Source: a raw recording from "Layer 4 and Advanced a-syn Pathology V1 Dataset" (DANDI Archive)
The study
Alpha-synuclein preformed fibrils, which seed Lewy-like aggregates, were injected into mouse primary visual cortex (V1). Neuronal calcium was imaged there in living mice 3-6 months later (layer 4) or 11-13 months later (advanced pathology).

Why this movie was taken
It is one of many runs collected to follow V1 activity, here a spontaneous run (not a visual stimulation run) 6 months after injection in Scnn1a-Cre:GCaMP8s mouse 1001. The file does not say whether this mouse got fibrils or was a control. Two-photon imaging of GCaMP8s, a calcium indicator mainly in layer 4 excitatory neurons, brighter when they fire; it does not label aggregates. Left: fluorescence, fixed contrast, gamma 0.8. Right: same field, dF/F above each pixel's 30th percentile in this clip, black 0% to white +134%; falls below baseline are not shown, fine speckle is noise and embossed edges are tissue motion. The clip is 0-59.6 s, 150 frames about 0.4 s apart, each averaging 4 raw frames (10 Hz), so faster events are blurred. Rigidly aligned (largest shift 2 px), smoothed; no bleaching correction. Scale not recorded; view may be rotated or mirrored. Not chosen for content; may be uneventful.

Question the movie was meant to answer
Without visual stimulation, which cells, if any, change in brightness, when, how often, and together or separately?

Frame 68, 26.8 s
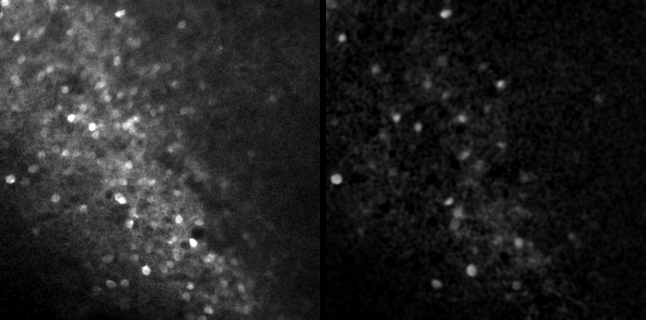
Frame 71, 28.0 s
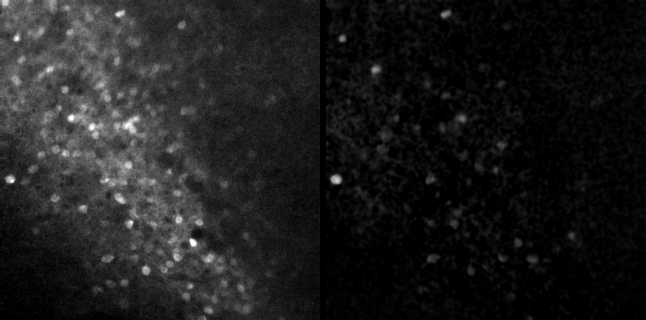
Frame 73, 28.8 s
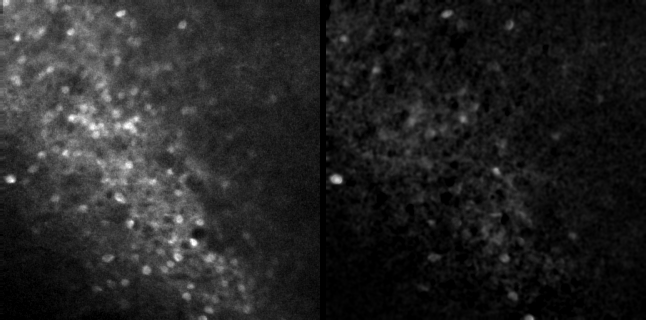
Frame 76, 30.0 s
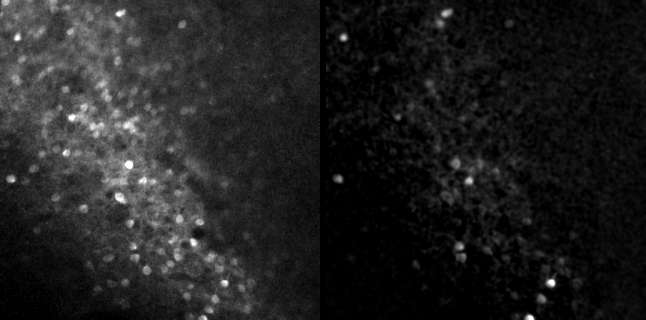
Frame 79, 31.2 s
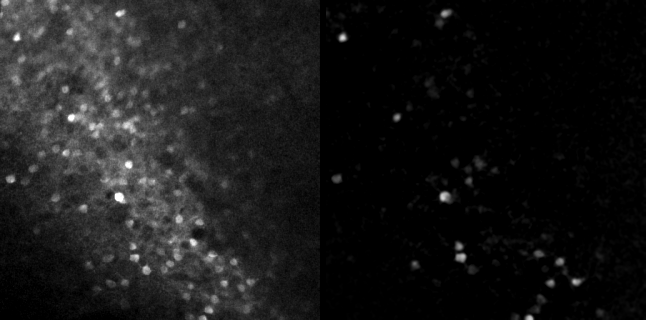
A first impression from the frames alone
The active set may switch with gaze, by moving visual input across the layer 4 map. The active set changes at 27-30 s and 42-45 s, and members then stay elevated for many seconds, although the sensor's signal decays in well under a second. Activity is concentrated at the lower end at 30-39 s, and by 42-47 s it has moved to the mid and upper band. Layer 4 of V1 is retinotopic and receives strong thalamic drive. If any light or static screen was visible during the spontaneous run, an eye movement accompanying a body movement would swap one sustained, spatially grouped set for another. The notes consider arousal and focus but not gaze. Eye position and lighting are unknown here.

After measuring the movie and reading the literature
Active cells change; gaze untested, focus drift possible
In one minute of recording without visual stimulation, many mouse visual cortex cells brightened or dimmed for many seconds near 29 and 42-45 seconds, but the groups are intermixed, eye position was never recorded, and a small focus change may explain part of the switch.

The tests that would decide the gaze idea cannot be run: the record holds no eye position, running, lighting or z-stack.

What is seen is a change in which cells are bright. Of 160 cell-like regions, 17 exceed dF/F 0.25 at 8-26 s, 18 at 30-39 s and 36 at 45-60 s. Thirty-four of 153 episodes last over 10 s, longer than sensor decay would give. The sets are mostly different but not exclusive: overlap of first and last is 0-1 with the clip's baseline and 4-7, near chance, with lower baselines, because a baseline taken within one minute hides cells that stay bright.

The spatial claim is half right. The mid band goes from 3 to 17 active regions, but the lower end stays at 12 then 11, with largely different cells. The centroid shift (p=0.019) used windows chosen after seeing the movie, and the sets are not compact.

Timing is mixed. In the first change 12 regions join over 29.2-36.8 s, unlike one displaced image. In the second, 34 join over 40-54 s but most cluster at 41.6-42.8 and 44.4-46.0 s. That clustering would suit two abrupt events of any kind, including eye movements, body movement or a focus step.

Focus is the serious rival. Texture more than 16 px from any changing cell steps at 41-43 and 44-46 s, matching those clusters, and stays changed at a correlation of 0.955; a positive control in the grating run reaches 0.936 and recovers. This clip has the largest texture change of six. Axial motion is known to dim some structures and brighten others in running mice. Against focus as sole cause, decorrelation is largest beside changing cells, plateaus fluctuate independently, inspected cells are visible beforehand, and far texture hardly moves at the first change.

Gaze has little independent support. Within-set co-variation in the same field's grating run is not significant, a weak test. Published V1 layer 4 saccade responses are relatively sparse, and saccade signals include non-visual input.

I conclude that ordinary spontaneous turnover is the likeliest main cause (about 0.5), focus shift next (0.38), gaze about 0.07. Turnover occurs in 5 of 5 other movies; this spatial change and its cause are tested in one clip of one mouse whose treatment is unknown.

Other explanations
(1) Small axial/focus shift as main contributor, about 0.38, higher for C than for B. For: this clip has the largest texture change of the six (dark-texture B-C 0.875, A-C 0.89; 0.93-0.97 elsewhere); ROI and texture state matrices correlate 0.96, against 0.55-0.79 elsewhere; >16 px from changing cells texture correlation falls to 0.955 and stays low; on held-out odd frames the far-texture projection goes 0.39 to 0.66 at 41-43 s and 0.67 to 1.01 at 44-46 s, matching the two C onset clusters. Positive control: a transient event in the same mouse's grating run drops far texture to 0.936, then recovers. Cell centroids move 0.9 px (C) and 0.78 px (A) against 0.27 px in stable cells, though other movies give similar shifts (0.43-1.26 px). Against: decorrelation is greater within 6 px of changing cells (0.88-0.90) than far away; 17 stable ROIs keep amplitude ratio 1.0 and width 3.06 px (they were selected for stability, so weak); far texture moves little at B onset (about 0.2). Out-of-focus neuropil activity could also change far texture.
(2) Gaze over the retinotopic map, about 0.07. For: post-hoc centroid shift p=0.019; the two clustered C steps could be two saccades; head-fixed mice make about 3 saccades per minute. Against: B onsets spread over 7.6 s; sets interspersed, lower end still active; no significant co-variation within sets in the same-field grating run (p 0.08-0.16; weak, no stimulus times).
(3) Non-visual saccade, running or arousal input: inside the best explanation, not separable.
(4) Fibril-driven hyperactivity: treatment unknown, untestable.

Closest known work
Nearest opened: PMC9534749 (passages), mouse V1 saccade responses combine visual and non-visual pulvinar input and persist in TTX-blinded mice. Same: V1, head-fixed mice, eye-movement idea. Differs: tracked eyes, saccade-locked electrophysiology, no seconds-long change of active set. Left as new: only the seconds-long turnover in this one clip, cause unknown.
PMC10506534 (passages opened): includes Scnn1a cells; about 5% of neurons saccade-responsive on grey screen, V1 layer 4 rates lower than layers 5-6. Differs: tracked eyes, pooled sessions.
PMC5030095 (passages opened): in darkness excitatory V1 cells, layer 4 included, largely unresponsive to locomotion. Differs: running and lighting known.
PMC7318612 (passages opened): z-motion during running dims some V1 structures and brightens others over 60 s. Same: opposite simultaneous changes. Differs: boutons, reference volume.
PMC8376248 (not opened; abstract): stable and transient spontaneous ensembles in visual cortex layer 2/3. Differs: layer 2/3, weeks.
PMC8643497 (passages opened): raised spontaneous activity and synchrony after fibrils. Differs: somatosensory layer 2/3, known treatment.
PMC10060165 (passages opened): GCaMP8s kinetics; plateaus of many seconds exceed sensor decay (inference).

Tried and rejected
Duplicate frames and saturation: no identical consecutive frames, 0.1% saturated. Lateral motion as whole cause: residual within about 0.4 px. Spatial compactness: none. Centroid-shift test for focus: suggestive in a check, not diagnostic because other movies match it. Grating-run co-activation: not significant. Same-field use of the other spontaneous clip: different field. Excerpting and baseline: the 30th-percentile baseline inside a 60 s clip hides cells active throughout and makes sets look more exclusive; lower baselines raise A-C overlap from 1 to 4-7. Averaging 4 raw frames blurs onsets to 0.4 s but cannot create plateaus of many seconds. A single optical plane could create apparent switching through axial motion; not removable.

